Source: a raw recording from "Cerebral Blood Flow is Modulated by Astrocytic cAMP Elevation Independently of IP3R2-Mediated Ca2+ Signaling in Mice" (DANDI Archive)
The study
The authors ask whether raising cAMP in mouse cortical astrocytes changes blood vessel diameter, and whether this needs calcium release through IP3 receptor type 2 (IP3R2). AAV-delivered bPAC, a bacterial adenylyl cyclase, makes cAMP in astrocytes under blue light.

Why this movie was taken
It is one of many recordings comparing IP3R2 knockout and wild-type mice; it was not picked for what it shows and may be uneventful. An awake female IP3R2 knockout, about 15 weeks old, is filmed from above over somatosensory cortex with a one-photon macroscope. Albumin-mScarlet labels plasma, so surface vessels are bright; astrocytes, cAMP and calcium are not shown. Left: fluorescence. Right: smoothed change from the first 14 s, -5% black to +5% white, mid-grey none. Bright lines on both walls mean widening, dark lines narrowing, one of each movement. Blue light is on 14.2-15.2 s; its leak can dim all vessels then. The clip is an excerpt, 0-89.4 s, 150 frames of three averaged raw frames (0.6 s each). Small sideways shifts were corrected and broad brightness changes divided out; slow, even brightening of all vessels can come from background bleaching. Scale not recorded.

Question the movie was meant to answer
Without IP3R2, do surface vessels change diameter after the light pulse, and if so where, when and in which direction?

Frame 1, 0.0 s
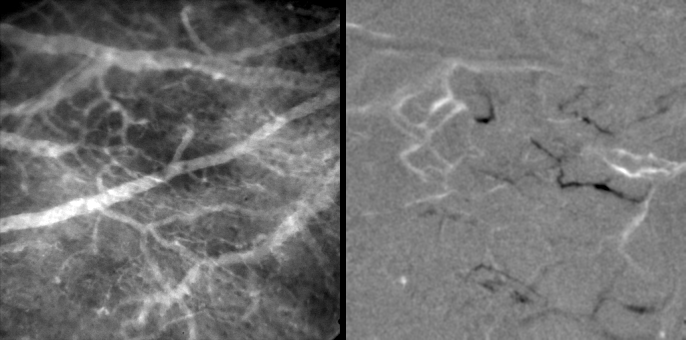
The cortex's surface blood supply is at rest, before the light pulse, with albumin-mScarlet filling the plasma of broad pial trunks, their branches and a finer network between them. Pial arteries feed penetrating arterioles and capillaries, and veins drain them. Smooth muscle sets arterial diameter, while veins are more passive. This label alone does not securely tell the two apart. Astrocytes wrap vessels within the cortex with endfeet and can release vasoactive signals. The experiment will use light to make bPAC raise astrocytic cAMP, asking whether vessel tone changes when IP3R2, a major route for calcium release from astrocyte stores, is missing.

Blood flow is already uneven in this awake mouse. Several small vessels differ from their 14 s average along their whole width, some brighter and some darker, rather than as paired wall lines. Red cells exclude the dye, so these are probably passing shifts in plasma and red-cell content, though small calibre changes cannot be excluded in vessels this thin. One brighter network joins the upper trunk, where a faint bright streak continues along one side, perhaps plasma-rich blood streaming in from it. The large trunks show no clear paired widening or narrowing, so this variability is the background any light response must exceed.

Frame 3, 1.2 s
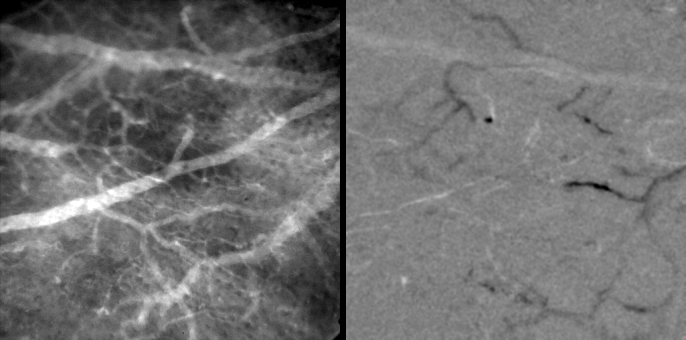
Blood carrying more dye clears the small network beside the upper trunk within about a second, which is too fast and too travelling to be a change in vessel tone. The network's branches go from brighter to darker than their average. Meanwhile a bright streak lengthens along the trunk, and by 1.2 s a dark streak turns out of the network and follows the trunk's near wall. This supports the earlier guess of plasma-rich blood streaming in, followed by blood richer in red cells. Converging small branches that feed a trunk in unmixed layers make this trunk probably a vein.

One thin vessel in the middle of the field is still dark along most of its length, but its end farthest from the right-hand trunk has cleared by 1.2 s. Blood is therefore moving through it, and the dark part is probably rich in red cells and poor in plasma rather than stalled.

The central trunk has a faint bright line along one wall and only a weaker hint on the other, too slight to call dilation. The light is still off, so this is all spontaneous.

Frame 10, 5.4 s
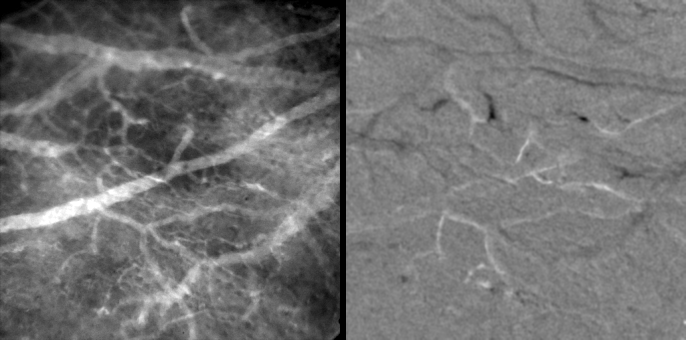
Blood keeps re-sorting itself in the small vessels, with no convincing change in tone. In the upper trunk, the dark streak turning out of the network runs on along the near wall by 1.8 s and fades by 3.0 s, while the network behind it brightens. This repeat supports laminar inflow into a vein.

The thin mid-field vessel clears progressively toward the right-hand trunk, its outlet last at 3.0 s, so plasma-rich blood replaces the dark blood within about two seconds. A plasma-rich pulse also climbs a lower tributary from 1.8 s and runs along the right-hand trunk past this junction by 3.6 s. Two converging inflows suggest that trunk is also a vein. A short branch of the upper network instead stays dark from 3.0 s, perhaps packed with red cells.

The central trunk and its side branches behave differently, showing dark lines together around 2.4 s and bright ones at 5.4 s. This might be spontaneous arterial calibre fluctuation, but the bright lines are not clearly paired, and relief across the field from 4.8 s suggests slight tissue movement contributes.

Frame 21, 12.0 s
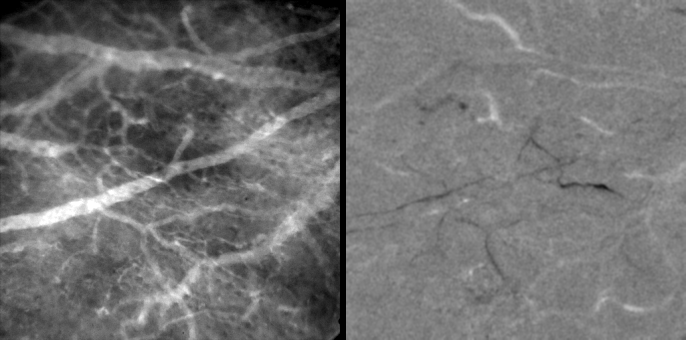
The central trunk is changing calibre spontaneously before any light, so it is probably an artery whose smooth muscle tone is fluctuating. At 6.0-6.6 s bright lines run along both its walls and several of its branches brighten too, as the trunk widens by about 5%. By 7.8-8.4 s thin dark wall lines replace them, and a weaker widening at 10.8 s gives way to dark again by 12.0 s. Sideways movement would give opposite signs on the two walls, and the other trunks do not follow, so this is a real change in width, although slight tissue movement accompanies the first swing.

The upper trunk instead brightens across its width at 8.4 s and dims by 10.8 s, more like changing blood content in a vein. The mid-field vessel stays plasma-rich until about 10.2 s, then a dark segment enters at its far end and has passed its middle by 12.0 s, again moving toward the right-hand trunk. The short dark branch of the upper network has also cleared by 9.6 s, so any red-cell packing was temporary, but its neighbour darkens in turn.

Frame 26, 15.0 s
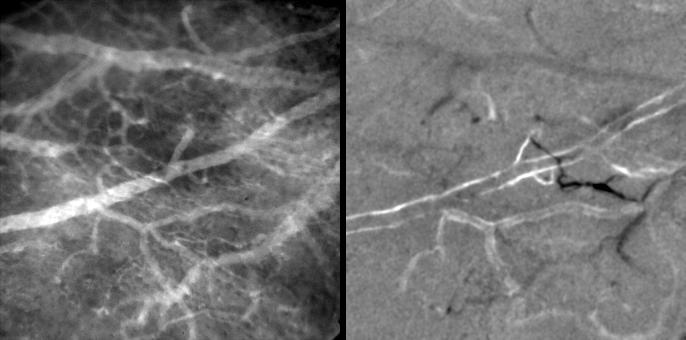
The central trunk and its branches begin to dilate during the light pulse, more strongly than in any earlier fluctuation. The dark wall lines have faded by 13.8 s, so tone is back near average. At 14.4 s two short side branches and the adjoining trunk wall brighten, and by 15.0 s sharp paired lines run along most of the trunk and its lower branches, a widening of about 9%. This strengthens the artery identification: smooth muscle is probably relaxing, perhaps spreading from the small branches, as dilation does in other awake mice (PMC7481125). Light leak would dim vessels, not brighten both walls.

The timing fits the light, but one trial cannot prove it. In neurons bPAC can raise cAMP within about a second of a flash (PMC8522238), yet astrocytes must still signal to muscle. Blue light alone also dilates cortical arterioles in mice without light-sensitive proteins (PMC5290324), and a spontaneous wave or arousal remains possible. If cAMP is responsible, it does not require IP3R2.

The upper trunk only dims across its width, perhaps from leak. The mid-field vessel darkened before the light and feeds a dark streak along the right-hand trunk's wall, supporting venous drainage. A broader dark streak arrives separately from a lower tributary.

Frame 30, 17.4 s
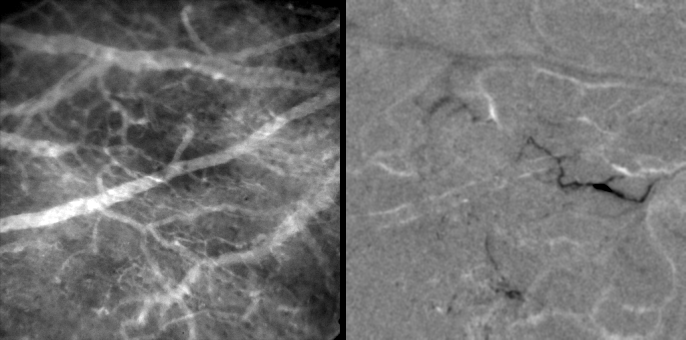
The central artery's dilation proves brief: its smooth muscle relaxes most at about 15.6 s, when the trunk is roughly 13% wider, then regains tone within roughly two seconds. Paired wall lines along the trunk, side branches and lower branches are strongest at 15.6 s, just after the light ends, and weaken by 16.2 s. The lower branches have returned to average by 16.8 s, before the trunk, which keeps only faint lines at 17.4 s. A thin dark line near the descending branch may hint at narrowing, but it is unpaired.

Such a quick rise and fall fits a transient arousal or spontaneous wave, or a direct light effect, better than sustained cAMP signalling; in neurons bPAC's cAMP signal takes about 10 s to halve (PMC8522238). A slower response could still follow.

The upper trunk dims again at 16.8-17.4 s with the light off, so leak alone cannot explain its dimming; changing red-cell content probably contributes. The dark streak from the right-hand trunk's lower tributary is gone by 16.8 s, so that red-cell-rich pulse has passed. The mid-field vessel stays dark and still feeds a thin dark stream into the trunk, so its outflow continues.

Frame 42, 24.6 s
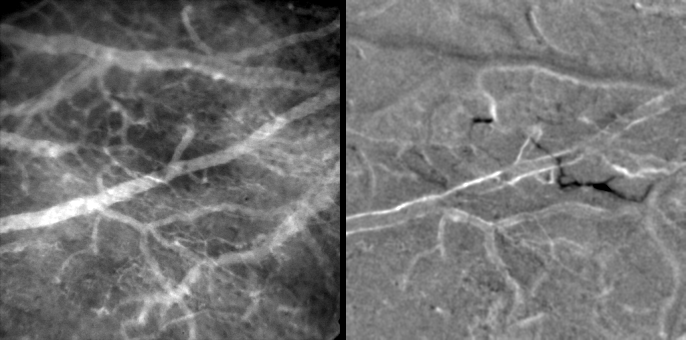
The central artery is dilating again at 24.6 s, about nine seconds after the light ended, and is already about 8% wider. Bright lines run along both walls and onto its upper side branch, while the lower branches brighten across their width. The rise is not steady: a modest widening of about 4% at 19.2 s, strongest along one wall, gives way to near-average tone at 21.0 s, with slight darkening of a lower branch, then returns weakly at 22.2 s before this sharp step after 23.4 s. Smooth muscle is probably relaxing, either as a delayed cAMP effect without IP3R2 or as another spontaneous or arousal-driven wave; persistence would favour the former.

The upper trunk stays dim but carries a bright stream along one wall, supporting layered venous inflow. The mid-field vessel remains dark, and its dark stream still enters the right-hand trunk; because a streak in moving blood must be resupplied, steady red-cell-rich flow is more plausible than a stall. A short upper-network segment darkens, nearly clears at 23.4 s and darkens again, probably from intermittent red-cell packing.

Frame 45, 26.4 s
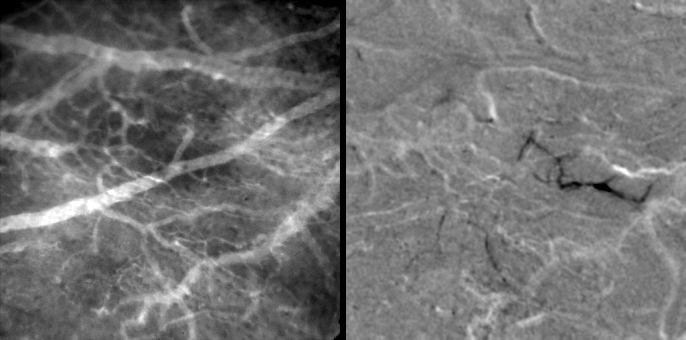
The second large dilation ends as quickly as the first, so the central artery's smooth muscle is regaining tone rather than holding a relaxed state. The trunk is widest at 25.2 s, by about 10%, its paired wall lines weaken at 25.8 s and are almost gone by 26.4 s. The lower branches again recover before the trunk, then overshoot. By 26.4 s they and the short upper side branch carry thin dark lines, which suggests slight narrowing, although more red cells could also darken vessels this thin.

A lack of persistence weakens the delayed-cAMP reading. Two brief waves, with branches leading each recovery, fit spontaneous vasomotion or repeated arousal better, though cAMP could still have shaped the second.

The right-hand trunk and its lower tributary brighten softly across their width as the artery narrows, probably from more plasma-rich venous blood. The upper trunk's dimming also eases. The upper-network segment largely clears by 26.4 s, while the mid-field vessel stays dark and keeps draining dark blood into the right-hand trunk.

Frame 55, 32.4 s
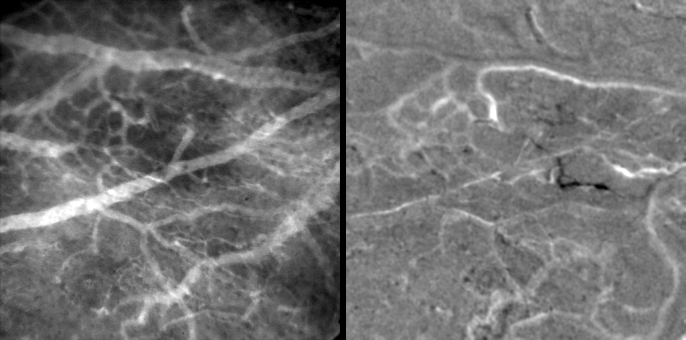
The central artery mostly holds its tone near average, so no sustained dilation builds up over the 17 s after the light. Its lower branches lose their slight narrowing by 27.6 s and then change little. At 32.4 s the trunk widens again by about 3%; a bright line appears along much of it, largely on one side, and the short side branch brightens. The dark line beside that branch is a separate thin vessel, which runs on into the mid-field vessel.

Blood content changes more than calibre. The short upper-network segment darkens strongly at 27.6-28.2 s and clears by 31.2 s, probably as packed red cells pass. Its neighbours then brighten, and the bright stream along the upper trunk strengthens, supporting plasma-rich, layered venous inflow.

The mid-field vessel briefly carries a plug of plasma. Its upstream end and middle clear at 31.8 s, and by 32.4 s the plug has reached the outlet while dark blood refills the vessel behind it. The vessel is therefore flowing quickly toward the right-hand trunk, so its usual darkness reflects red-cell-rich blood rather than a stall.

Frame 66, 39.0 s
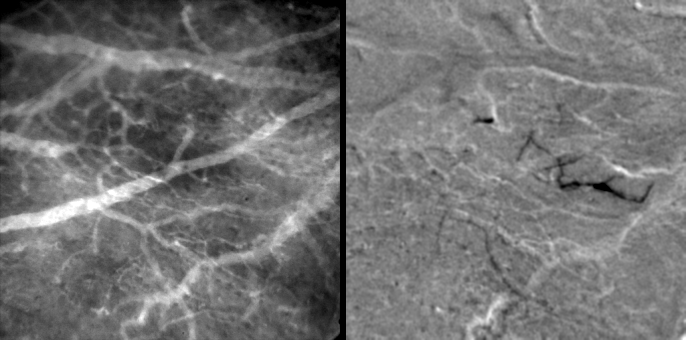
The central artery shows no lasting dilation and ends with its branches slightly constricted. The small widening of the trunk fades by 33.6 s, returns most clearly at 36.0 s, at about 4%, and is gone by 39.0 s. Its wall line is mostly one-sided, but the width itself rises along the whole trunk, so weak vasomotion is more likely than movement alone. At 39.0 s the short side branch darkens and two lower branches carry dark lines, which fits a brief rise in smooth muscle tone. The right-hand trunk again brightens softly as this happens, as it did at 26.4 s, probably because its blood is richer in plasma.

The mid-field vessel's outlet refills with dark blood by 33.6 s and stays dark, as the plasma plug leaves and red-cell-rich flow resumes. The short upper-network segment darkens strongly at 37.8 s, probably with red cells, and by 39.0 s the bright stream it adjoins has weakened, consistent with less plasma entering the upper trunk.

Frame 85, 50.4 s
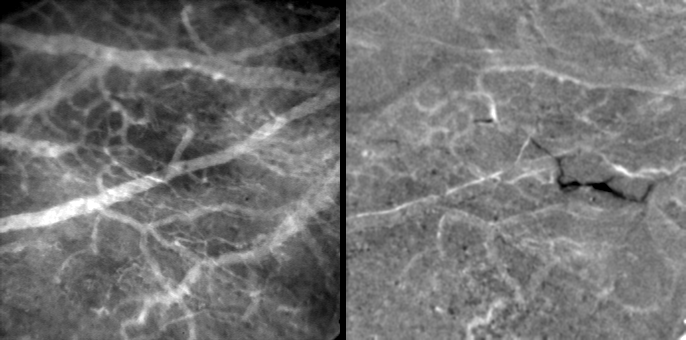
The central artery's tone keeps wavering about 35 s after the light, with no lasting dilation. The trunk widens by about 5% at 42.6 s, is slightly below its starting width at 44.4-46.8 s, and widens again by about 4% at 48.6 s and 3% at 50.4 s. Its bright line is mostly one-walled, with a fainter partner beyond the side branch. The lower branches brighten and fade roughly in step, so small spontaneous vasomotion is plausible. Slight tissue movement appears at 50.4 s as the last rise begins.

The mid-field vessel has still not cleared, and its thin connection passing the tip of the side branch stays dark with it. Its dark stream continues into the right-hand trunk, so red cells are still draining.

Plasma-rich blood enters the venules crossing the artery at 39.6 s, fills the upper loops by 40.2 s and flushes the tributary into the upper trunk at 40.8 s; several branches then darken by 42.6 s. This ordered travel again fits plasma-rich blood followed by red cells, entering a vein.

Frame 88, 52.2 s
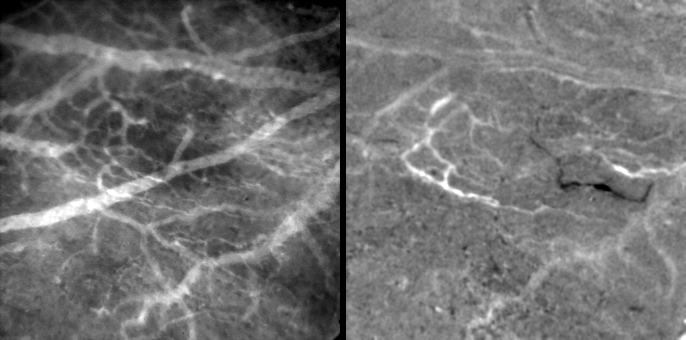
The central artery completes another brief dilation at 51.0 s, nearly 36 s after the light, and its smooth muscle recovers tone within about a second. The trunk is about 7% wider; wall lines sharpen on both sides toward its far end and the side and lower branches brighten with it, so the one-walled rise at 50.4 s was probably the start of a real, uneven widening. The lower branches lead the rise and fade first again, and the trunk is back near average by 52.2 s. Slight tissue movement accompanies the rise, as a small body movement would produce. This recurring pattern fits spontaneous vasomotion or arousal better than a lasting cAMP effect.

As the artery recovers, a chain of small vessels crossing it fills with brighter plasma, first at the crossing at 51.6 s, then through loops toward the upper network by 52.2 s. These are probably venules draining toward the upper trunk, which also brightens. The right-hand trunk brightens too, as it did after earlier widenings.

The upper-network red-cell segment clears. The mid-field vessel and its thin connection remain dark.

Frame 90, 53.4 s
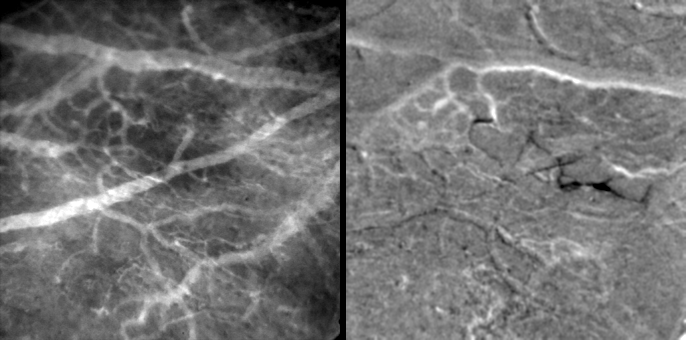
The plasma-rich blood that entered the chain of small vessels crossing the artery drains into the upper trunk within about 1.2 s, which confirms the direction I suggested. It spreads through the upper loops at 52.8 s, leaving the starting chain dimmer, and by 53.4 s it forms a sharp stream along the trunk's near wall. This ordered travel and unmixed entry strongly support venules feeding a vein, and argue against dilation. The short upper-network segment turns dark by 53.4 s, with a fainter dark loop behind it, probably as red cells follow the plasma.

The central artery probably overshoots into slight constriction, by about 1-2%, as its branches did at 26.4 s. Thin dark lines follow its lower wall in one stretch and its upper wall near the side branch, and that branch and the lower branches darken too. The lines are not paired, and wider relief at 53.4 s suggests movement contributes.

The mid-field vessel and its thin connection stay dark, and its dark stream still enters the right-hand trunk. The right-hand trunk's wider brightening fades.

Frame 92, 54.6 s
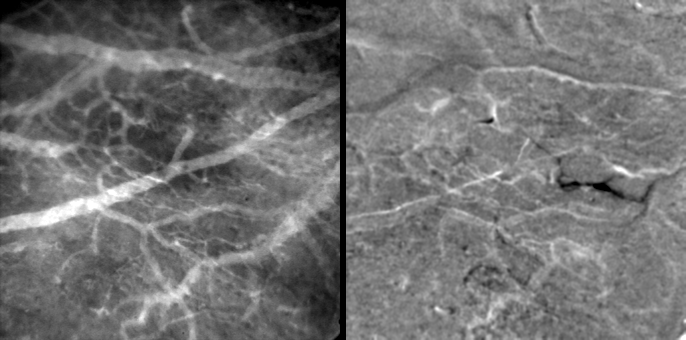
The central artery swings from slight constriction back toward widening, so its smooth muscle tone is still oscillating about 39 s after the light. The thin dark lines on the trunk and lower branches are gone by 54.0 s. By 54.6 s a bright line runs along the upper wall, continuing faintly past the side branch, which brightens along with the lower branches. The opposite wall shows little, so uneven widening is plausible, but tissue movement may contribute, as relief elsewhere also grows. Another rapid reversal so long after the pulse favours spontaneous vasomotion or arousal.

The plasma pulse is passing: the upper loops dim first and the upper trunk's stream thins, as expected for venous washout. The short upper-network segment is darkest at 54.0 s, then shrinks as the loop behind it clears, probably as red cells move on. The mid-field vessel stays dark, but a faint dark streak reaches the right-hand trunk, suggesting that some red cells still drain from it.

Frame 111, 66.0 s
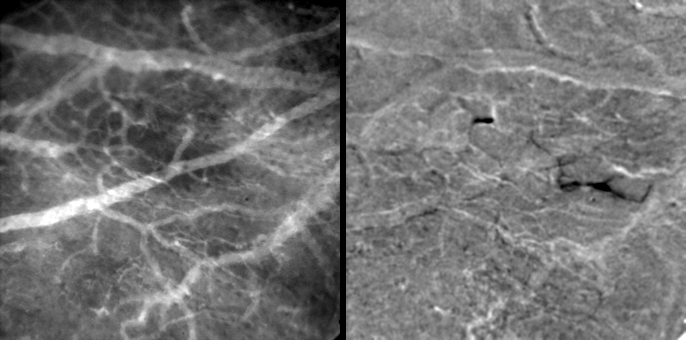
The central artery still shows only brief swings in tone and no lasting dilation 50 s after the light. It is near its starting width by 55.8 s, widens by about 5% at 59.4 s, when the side branch and lower branches brighten too, and is back by 62 s. At 63.6-66.0 s it is about 1% narrower, with a dark line along part of its lower wall. The 59.4 s rise occurs along the whole trunk, so it is probably real vasomotion even though its upper wall shows it best.

The upper venous network receives a second plasma pulse. It enters the venules crossing the artery at 55.2 s, fills the loops at 55.8 s, and at 56.4 s two tributaries brighten together and sharpen the stream along the upper trunk's near wall; both dim by 57.0-58.2 s. A weaker brightening comes at 62.4-64.2 s. The short dark segment clears or nearly clears each time and refills between, supporting intermittent red-cell packing.

The mid-field vessel stays dark. Its dark stream still enters the right-hand trunk, although that trunk's own brightening makes it less obvious. Both venous trunks brighten softly by 66.0 s, from plasma or background bleaching.

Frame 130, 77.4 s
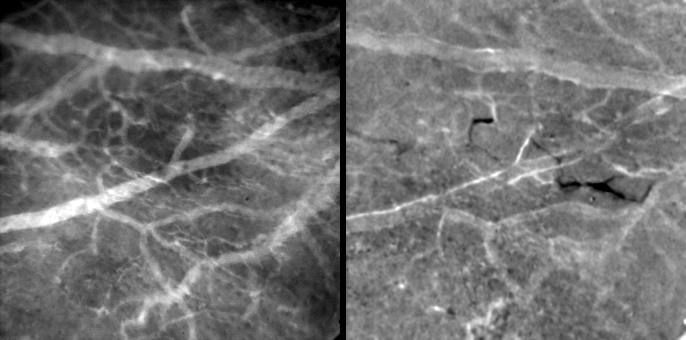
The central artery dilates twice more, by about 6% at 69.0-69.6 s and again by 77.4 s, and is back near average by 72.0 s in between. Each time its upper wall and side branch brighten, with the opposite wall joining beyond that branch, and at 77.4 s the lower branches brighten across their width. Simple sideways movement fits poorly, but the tissue shifts most clearly in the movie so far at 77.4 s, as the second dilation starts, so the mouse may have moved. With earlier swings near 6, 15.6, 25, 36, 42.6, 51 and 59.4 s, the larger ones recur roughly every 7-11 s. That falls within the 0.05-0.25 Hz range of vasomotion in awake mouse cortex (PMC12361817), though brief fidgets can drive such dilations too (PMC8802326). The dilation during the light may therefore have been one cycle of this activity, though light could have strengthened it.

A large plasma pulse comes after the first dilation: by 72.0 s the venules crossing the artery and the upper loops brighten, the short dark segment clears, and a stream enters the upper trunk at 73.2 s. Red cells probably refill the segment and its loop by 73.8 s. By 77.4 s that trunk brightens across its width while its stream fades, probably from altered blood content. The mid-field vessel stays mostly dark, but a faint plasma gap passes from its upstream end at 75.6 s to its outlet at 76.2 s, so it still flows.

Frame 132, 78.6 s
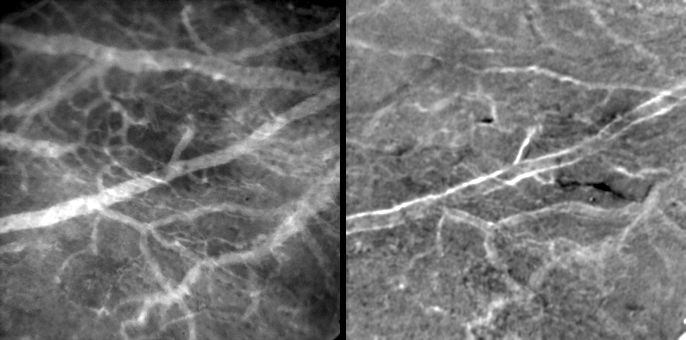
The central artery's dilation, under way at 77.4 s, grows into the broadest in the movie so far, about 13% at 78.6 s and more than 60 s after the light. The upper wall line strengthens first, and by 78.6 s paired lines run along nearly the whole trunk, including its far end. The side branch stays bright and the lower branches gain bright edges. Smooth muscle is probably relaxing along the whole arterial tree, perhaps after a body movement, since the tissue shifted as the dilation began. A spontaneous wave, or one driven by arousal, can therefore match the widening seen at the light pulse, which makes that response harder to attribute to cAMP.

Blood content shifts as the artery widens. The loop behind the short dark segment clears by 78.0 s and the segment then shrinks, probably as stronger inflow pushes red cells on. The upper trunk loses its full-width brightness while a near-wall stream sharpens, which fits layered plasma entry rather than venous dilation. The mid-field vessel stays dark; its thin connection seems fainter only where the widened artery's bright wall crosses it.

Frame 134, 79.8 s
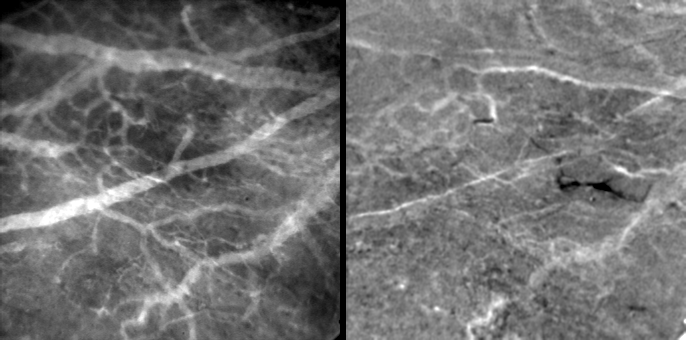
The central artery gives up more than half of its extra width within 1.2 s, from about 13% at 78.6 s to 5% at 79.8 s, so even this broad late dilation is as brief as the one at the light pulse, which fell just as fast. Its paired wall lines weaken by 79.2 s. By 79.8 s the lower wall line is nearly gone, the side branch and lower branches are close to average, and a thin upper-wall line remains. The branches again recover ahead of the trunk, as they did after the pulse, so smooth muscle probably retightens in the same way with or without light.

Plasma-rich blood reaches the venous side as the artery narrows. The upper loops brighten and the short dark segment clears at 79.2 s, then red cells probably refill it by 79.8 s. The venules crossing the artery brighten faintly, while the upper trunk keeps its sharp near-wall stream.

The mid-field vessel's connection shows dark again once the artery's bright wall recedes. The vessel is still filled with dark, probably red-cell-rich blood that drains into the right-hand trunk.

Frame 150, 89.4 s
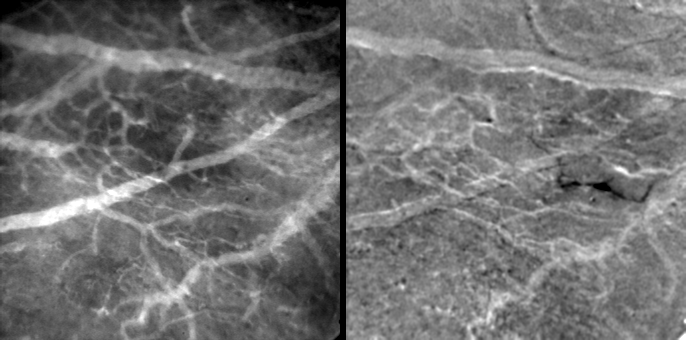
The central artery ends the recording near its starting calibre, with no lasting dilation 74 s after the light. Thin dark lines edge its side and lower branches and part of the trunk at 81.6 s, as the trunk narrows by 1-2%. It recovers by 82.8 s, widens by about 4% at 85.8-86.4 s, and is back near its starting width by 87.6 s. This last swing comes about seven seconds after the large one. It rises and falls smoothly over several frames, which fits slow smooth-muscle tone better than heartbeat aliased by the sampling, although the spacing is too variable to call a steady rhythm.

Plasma and red cells keep alternating in the venules: the short segment clears at 81.6-82.2 s as a plasma pulse passes into the upper trunk by 82.8 s, is darkest at 84.0-84.6 s and nearly clears by 89.4 s, as the venules crossing the artery brighten. The full-width brightening of the artery and upper trunk is probably bleaching or blood content. The mid-field vessel stays dark.

Without IP3R2, then, the artery widened briefly at the pulse, but similar later swings leave cAMP's role unproven in this trial.

